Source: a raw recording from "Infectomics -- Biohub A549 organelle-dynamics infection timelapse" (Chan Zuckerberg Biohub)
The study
The archive collects 3D timelapses of live A549 human lung adenocarcinoma cells carrying fluorescent reporters, uninfected or infected with Zika or dengue virus, filmed on a combined label-free and light-sheet microscope. With this marker there are 30 fields labelled dengue, MOI 5, and 6 uninfected fields.

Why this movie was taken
It is one field of many, from well C4, labelled dengue, MOI 5; it was not chosen for what it shows and may be uneventful. Left panel: fluorescence, green = SEC61B (endoplasmic reticulum), magenta = pAL40 (viral infection reporter). From general knowledge, not the record, such sensors are anchored in the endoplasmic reticulum and move into the nucleus when cut by the viral protease. Right panel: label-free phase of the same field, one plane. 67 frames, 30 min apart, 3 to 36 h after infection (taking 'hours post perturbation' as the first frame); 0.227 µm per pixel. Fluorescence is a projection that may miss part of the cells' depth, shown at gamma 0.7 with fixed contrast; bright parts can saturate. Bleaching, drift and focus are uncorrected. Row C wells look unlike row D whatever their label, so an unrecorded treatment is possible. Fields of one well may overlap.

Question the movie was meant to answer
Do the endoplasmic reticulum, the reporter's brightness and location, and cell shape and survival change over these hours, and if so, when and in which cells?

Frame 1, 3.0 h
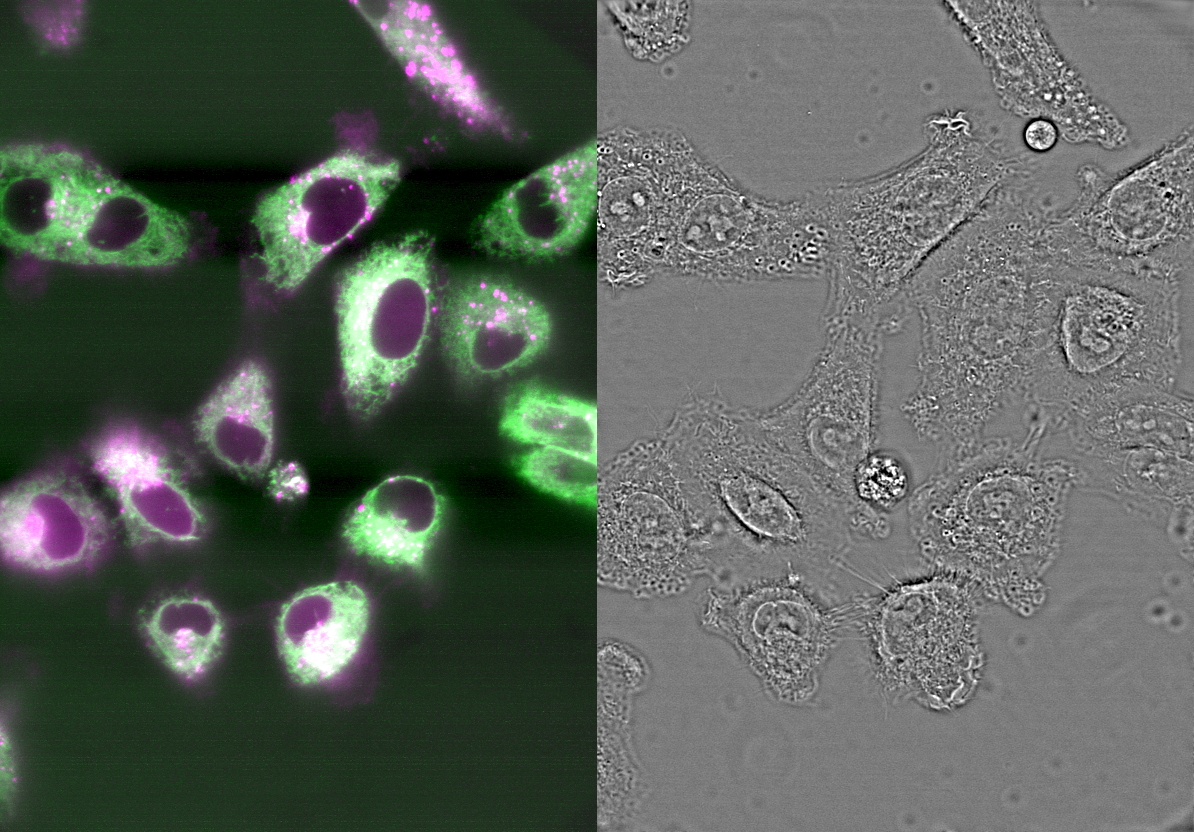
These are A549 lung epithelial cells whose endoplasmic reticulum (ER) is marked by SEC61B, part of the translocon through which new proteins enter the ER. Dengue depends on this organelle: in other work, its RNA is translated at the ER into a polyprotein, cut partly by the viral NS2B-NS3 protease, and copied in remodelled ER membranes. The pAL40 reporter is probably ER-tethered until that protease releases it to the nucleus, so the movie asks which cells start making viral protein, when, and at what cost.

At 3 h the cells look largely healthy: they are spread and attached, with visible nucleoli and fine fibres linking some neighbours. Their ER forms a lacy peripheral network, a dense mass beside the nucleus and a thin nuclear envelope. Reporter collects in juxtanuclear patches and puncta, perhaps Golgi or lysosomes, and is also diffuse in nuclei, strongly in some and faintly in others. Since little viral protease is expected this early, that nuclear signal is more likely uneven expression or leak than infection, so each cell must be judged against its own baseline. A small, round, granular body carrying both markers is probably a dying cell or its remnant, too early to blame confidently on the virus.

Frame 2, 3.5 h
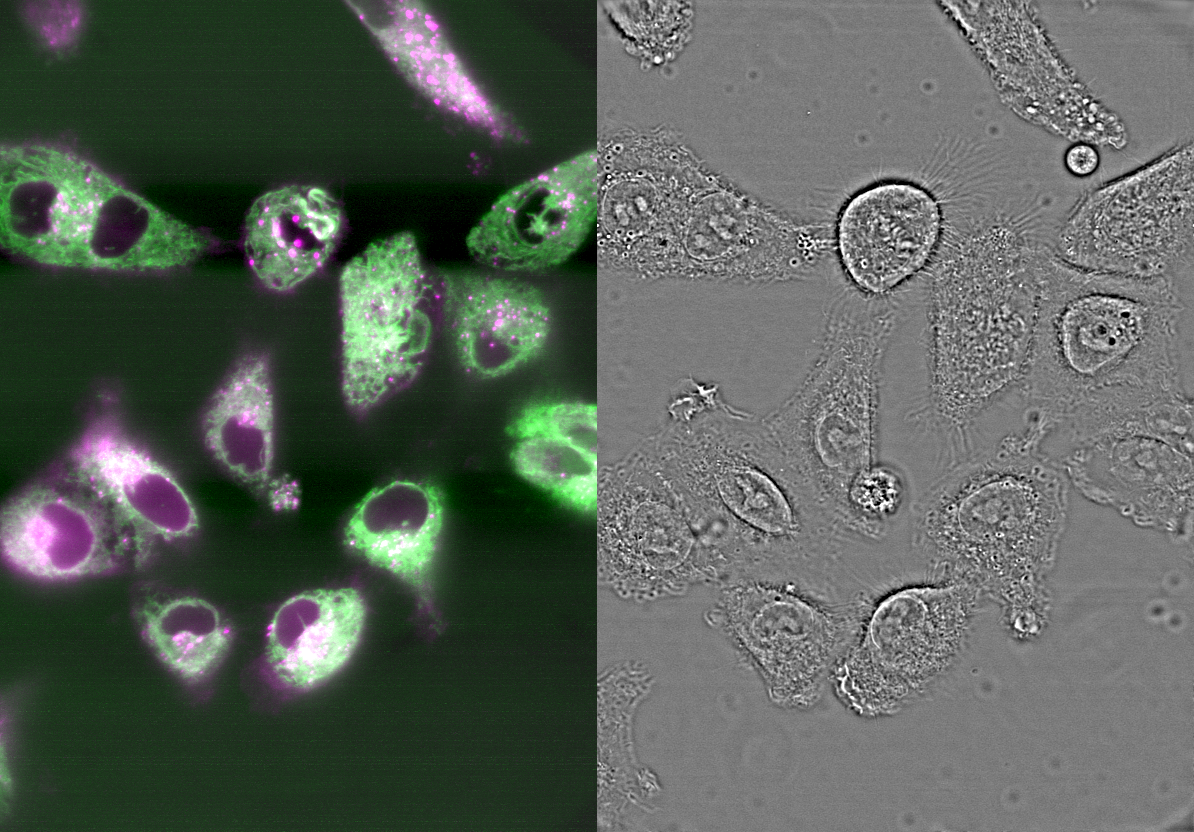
One cell has rounded up within 30 minutes, most likely to divide. The upper central cell, spread at 3 h, is now a smooth sphere tethered by fine retraction fibres, the adhesions a mitotic cell leaves behind to guide its re-spreading. Its ER has lost the lacy network and lies in curved, layered sheets, thickest in a folded bundle beside a small ER-free space. The oval nucleus is gone, and its diffuse reporter no longer stands out. This fits nuclear envelope breakdown, with nuclear contents mixing into the cytosol and the ER excluded from the spindle region. Apoptosis is less likely without blebs or fragments, but only two daughters would settle it.

Its neighbour has drawn in its edges, leaving fibres, and ER now covers most of where its nucleus was; this may partly be a change in depth, so its nuclear reporter cannot be read. Other cells show no clear nuclear gain, hence no sign yet of viral protease activity.

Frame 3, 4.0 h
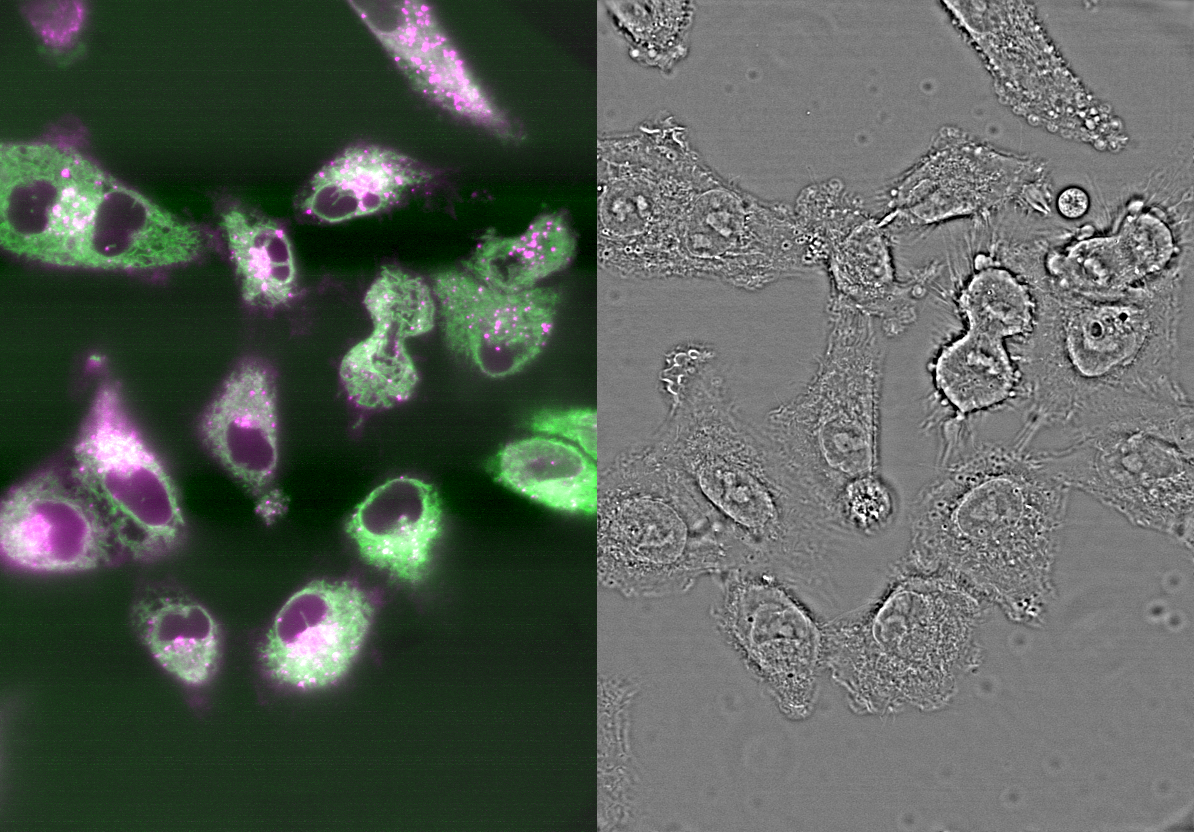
The rounded cell has divided, confirming mitosis: two daughters now sit apart where it stood, already flattening and re-spreading within 30 minutes. Each has rebuilt a nuclear envelope from ER, seen as a SEC61B rim around a lobed nucleus crossed by ER folds, as is common just after mitosis. Their reporter gathers beside the nucleus, probably in a reassembling Golgi or in endolysosomes; the faint diffuse signal inside is most simply explained by re-import and is not evidence of cleavage.

The neighbour that had drawn in its edges is now in cytokinesis, so its covered nucleus at 3.5 h was probably mitotic entry rather than a change in depth. Its furrow has pinched it into a dumbbell, dividing the ER between both halves around an ER-poor central channel, probably the spindle midzone.

The cell at upper right has contracted into a two-lobed body, perhaps also dividing, though retraction is possible. Other cells show no clear nuclear reporter gain. At this stage the cell cycle is still running.

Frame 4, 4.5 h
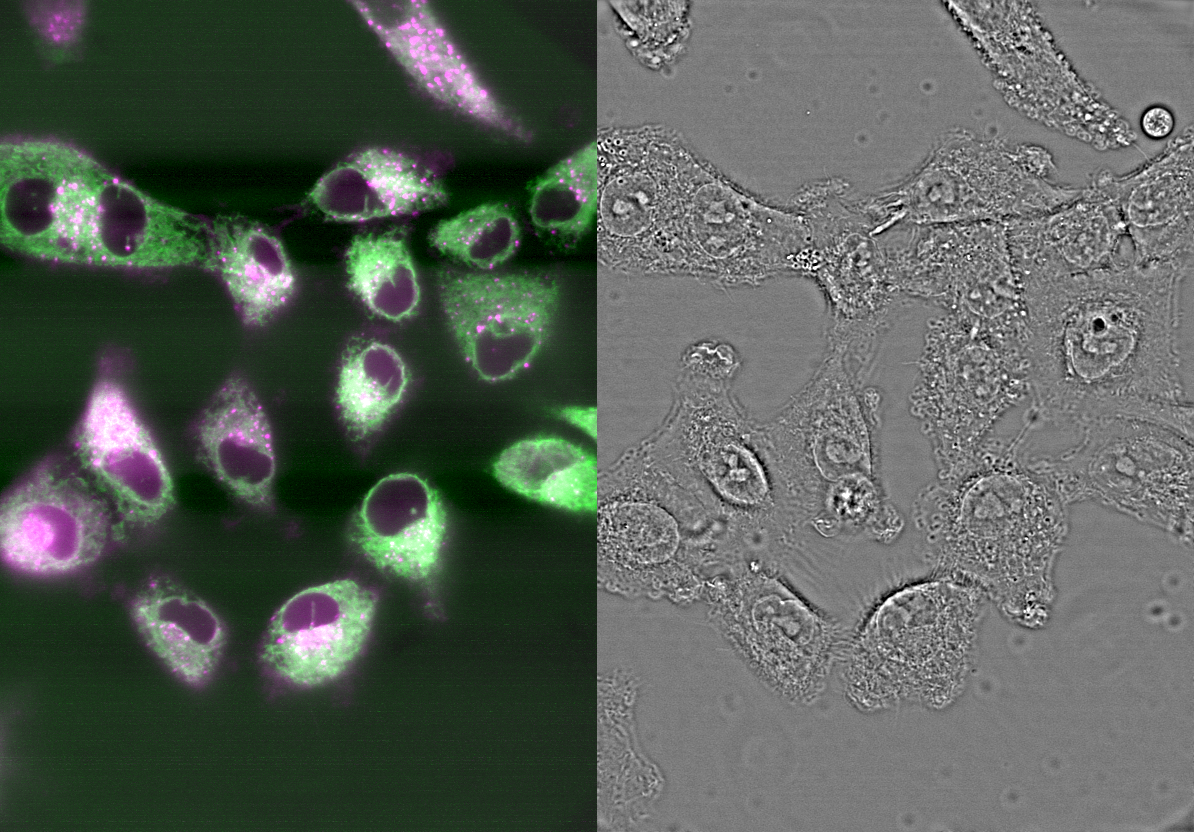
Two more cells have completed mitosis. The dumbbell cell has separated into two daughters that have flattened within 30 minutes, each with a SEC61B-lined nucleus, its ER massed to one side and a fringe of tubules growing outward. The two-lobed cell at upper right was also dividing, not retracting: it is now two spread cells, each with its own nucleus.

The new nuclei still carry notches and short ER folds, probably left where membrane closed around uneven chromosome masses. In the first pair, the upper daughter's nucleus has become a smoother oval. The lower one, beside the large binucleate cell, showed two profiles at 4.0 h and now shows one, which could mean that its lobes have merged or that one has turned out of view. These folds arose as the envelopes re-formed, so mitotic exit explains them better than viral remodelling. Reporter in the upper of these daughters has spread from a juxtanuclear cluster into scattered puncta, perhaps as Golgi or endolysosomes redistribute.

Faint reporter in the newborn nuclei is again best read as re-import. Non-dividing cells show no clear nuclear gain, so there is still no sign of viral protease activity or of a cell-cycle block.

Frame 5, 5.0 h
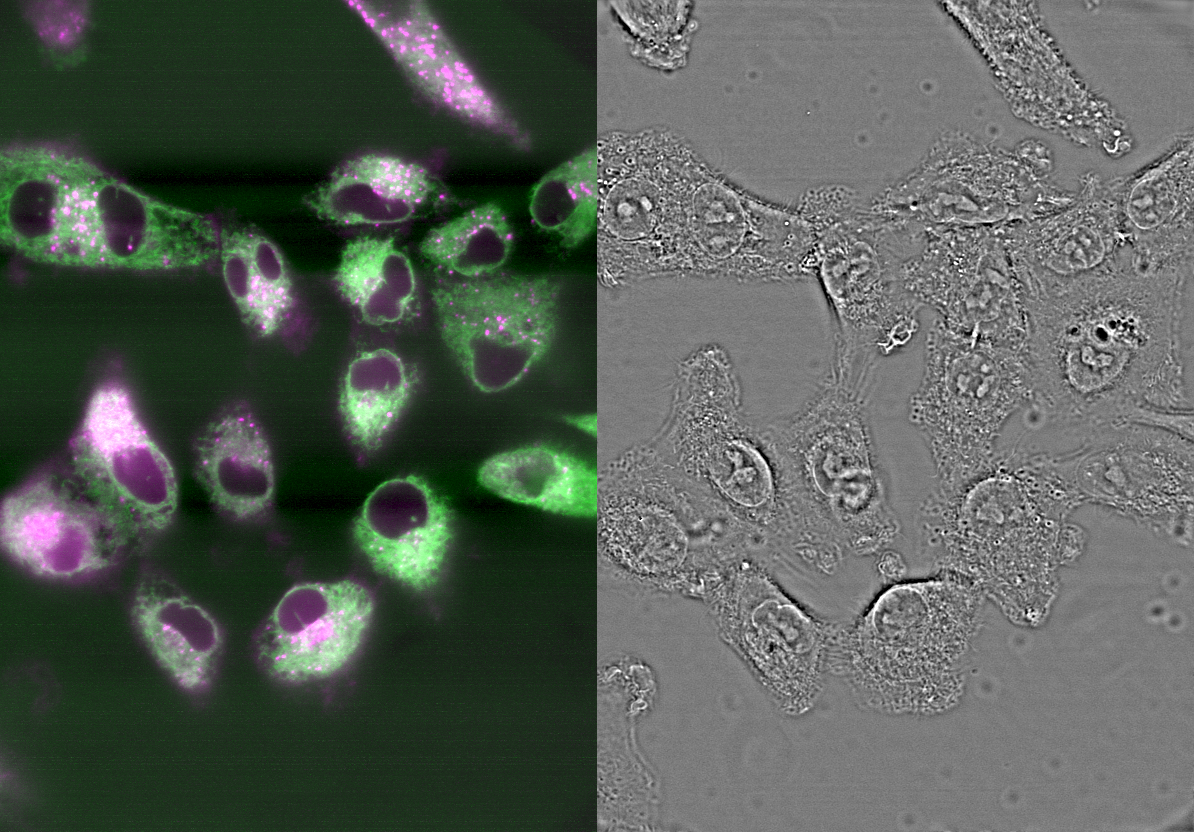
The cells that divided are now spread, interphase-like cells still reshaping their nuclei, and this reshaping differs from cell to cell. In the upper of the two adjacent central cells, a notched nucleus has become distinctly two-lobed, while its lower neighbour's ER fold has shortened.

The small cell beside the large binucleate one is the lower daughter of the first division. It shows two SEC61B-rimmed nuclear profiles, as it did at 4.0 h, although only one was clear at 4.5 h. No new rounding or furrow explains the return, so the post-mitotic nucleus probably stayed lobed, with one lobe briefly turned out of view; two separate micronucleus-like compartments left by mitosis are also possible.

In the broad, flat cell at right, several phase-dark bodies now sit beside the nucleus where one stood out before. They lie near its clustered reporter puncta, so they may be enlarging endolysosomes, though lipid droplets or macropinosomes are possible, and one cell cannot tie this to dengue.

Nuclear reporter shows no convincing gain in any cell, and the ER stays reticular: still no sign of protease activity.

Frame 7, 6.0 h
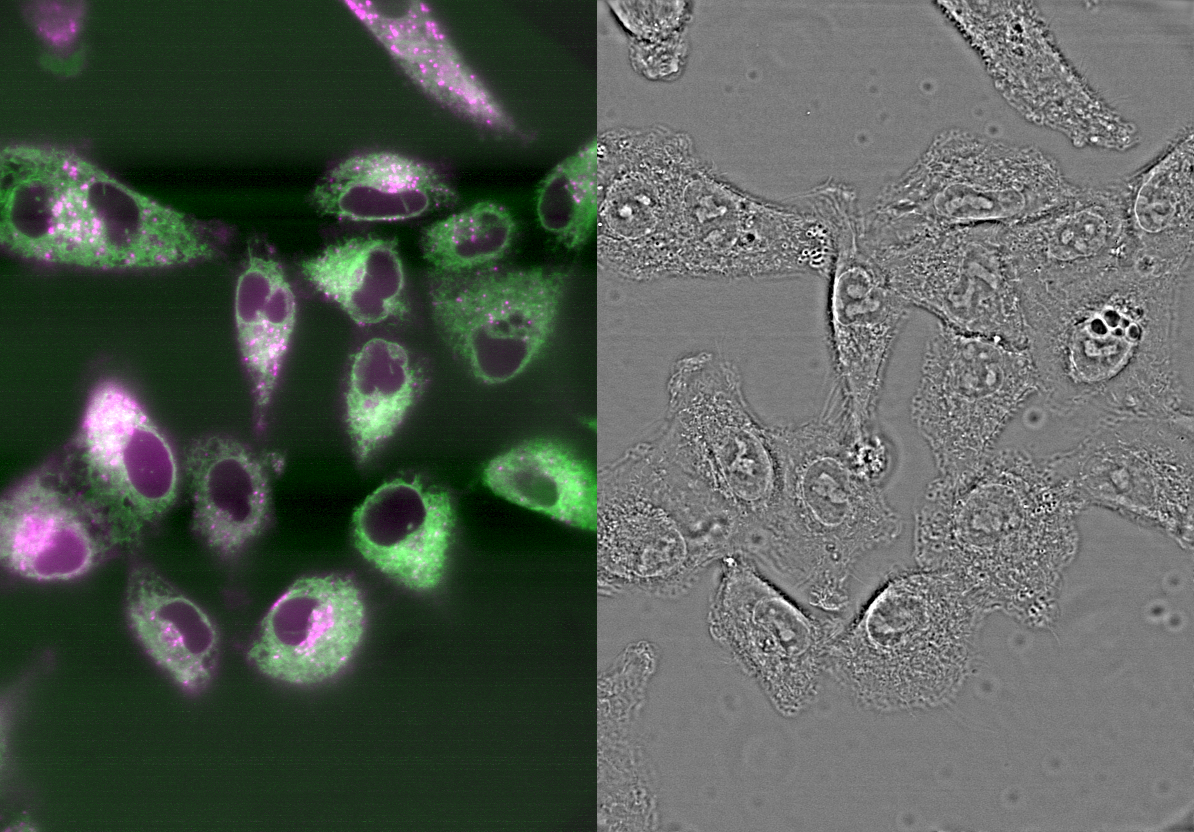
The broad, flat cell at right is building large vacuoles. Its phase-dark bodies have grown over the hour into a cluster of round compartments beside the nucleus, and SEC61B now shows matching ER-free holes, so they displace the ER and are probably not swollen ER. The reporter puncta there have thinned and do not fill the holes, which weakens a simple link to enlarging reporter-bearing endolysosomes; macropinosomes or other swollen endosomes remain possible. It is still one cell, so dengue cannot be blamed.

The small cell beside the binucleate one, a daughter of the 4.0 h division, has elongated with a tapered tail, suggesting migration. Its two nuclear profiles now meet at an ER-lined cleft, favouring one lobed nucleus left from that mitosis over two separate nuclei. In the lower central cell, a round body overlay and probably dented the nucleus; the nucleus is oval again, and a similar granular body now sits at the cell's edge, perhaps the same one.

Nuclear reporter shows no clear gain, and the ER remains reticular.

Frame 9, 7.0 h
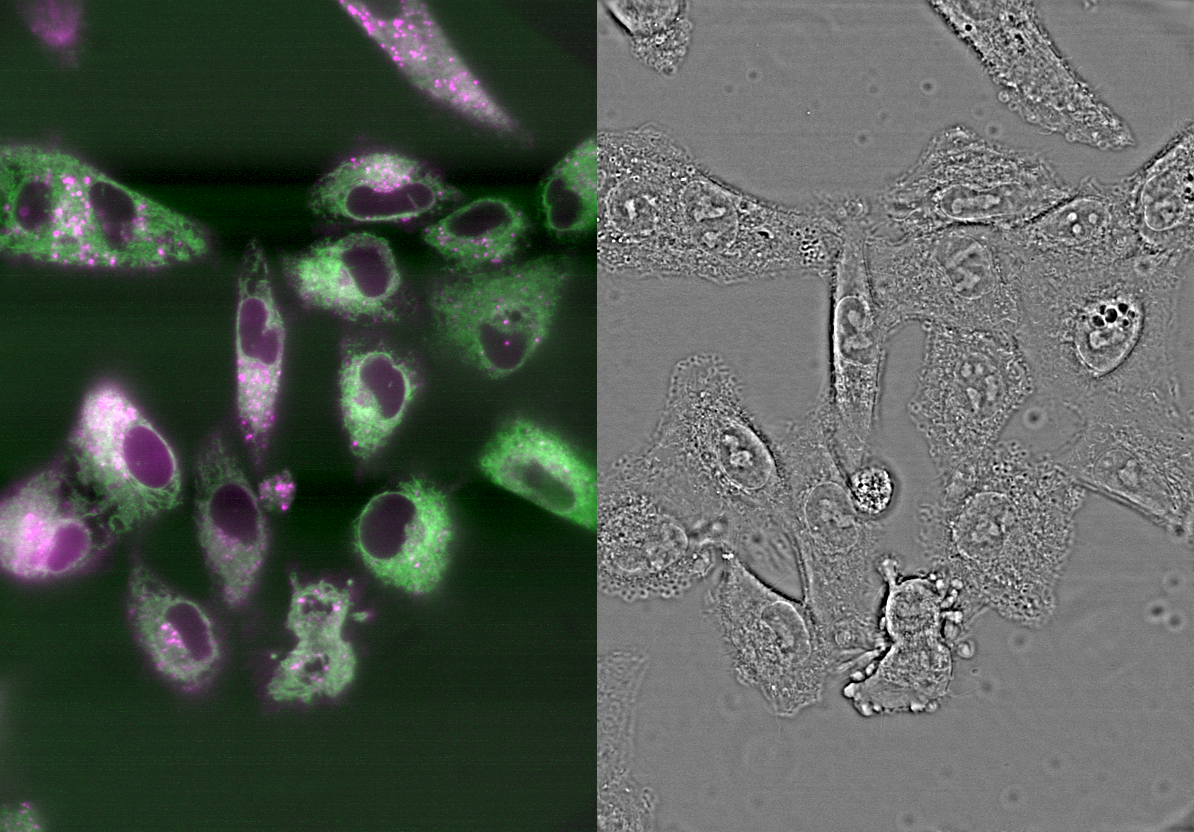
The cell at the bottom of the group is dividing, so 7 h after infection the cell cycle still runs. It rounded by 6.5 h and is now pinched into a dumbbell, each half holding ER around an ER-poor space, probably where the chromosomes lie. Blebs crowd both ends; with a central furrow they fit pressure release at the poles in cytokinesis better than apoptosis, though separated daughters must confirm it. At rounding, its juxtanuclear reporter ribbon broke into scattered puncta and its nuclear pool was lost, as expected if the ribbon is partly Golgi and the envelope opened.

The broad, flat cell's vacuoles briefly merged or enlarged at 6.5 h, then shrank along with their ER holes, so the growth I described at 6.0 h was not sustained. This favours dynamic macropinosomes or endosomes over progressive damage.

The granular body beside the lower central cell is now a compact, reporter-rich sphere, probably a dying remnant. The tapered cell has stretched into a spindle. No interphase nucleus clearly gains reporter.

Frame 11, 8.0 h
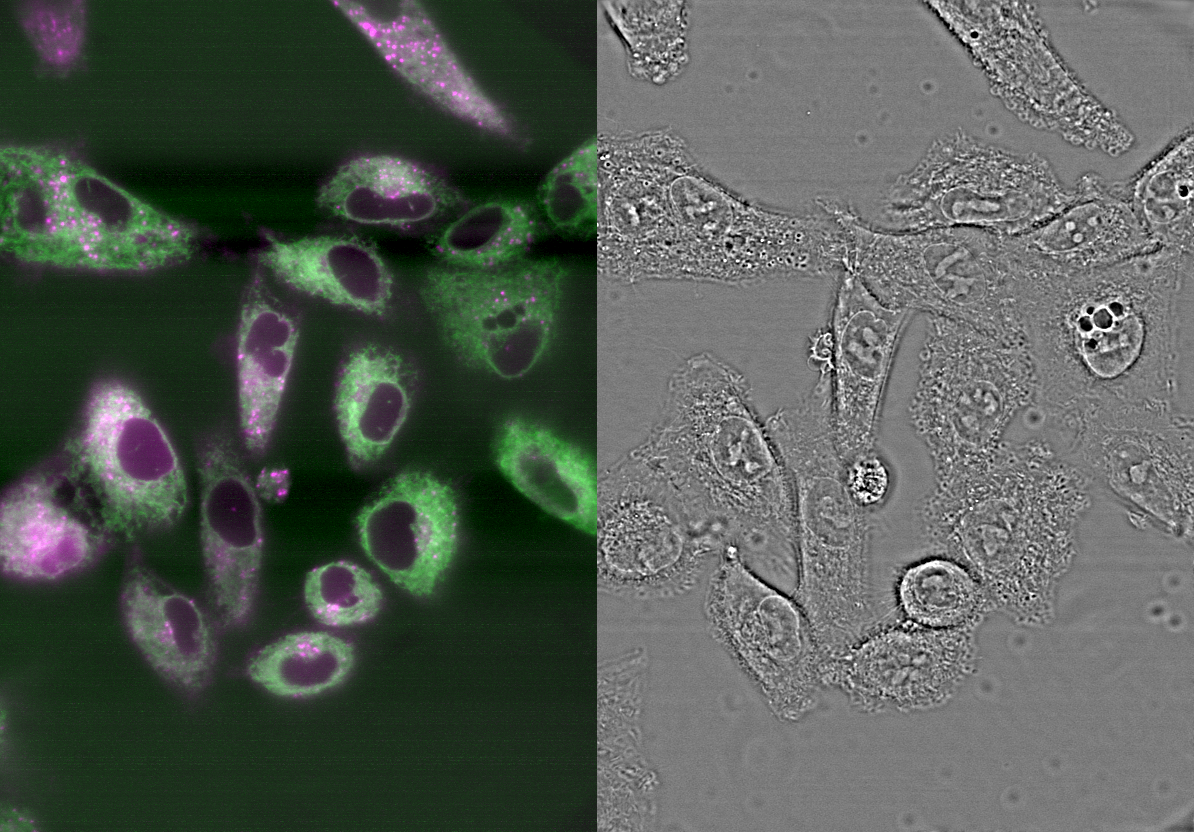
The cell at the bottom of the group has completed division, confirming that its polar blebs belonged to cytokinesis and not apoptosis. By 7.5 h two daughters had separated, each with a SEC61B-rimmed nucleus and the blebs gone. They recover unequally: the lower one has flattened, while the upper is still rounded at 8 h, probably because it has re-formed adhesions more slowly. In both, the scattered reporter puncta regathered beside the nucleus within 30 minutes, supporting a partly Golgi location. The reporter back in their nuclei is most simply re-import.

The broad, flat cell's vacuoles have enlarged again, with matching ER-free holes, so the shrinkage at 7.0 h was temporary. This swelling and shrinking still fits dynamic endosomes or macropinosomes, without excluding stress.

The spindle-shaped cell has shortened and broadened as its nuclear cleft deepened, perhaps as forces on the nucleus changed. The reporter-rich cell at far left now has ER and reporter overlying its nucleus, so its nuclear signal cannot be judged. Elsewhere, no clear nuclear gain suggests protease activity.

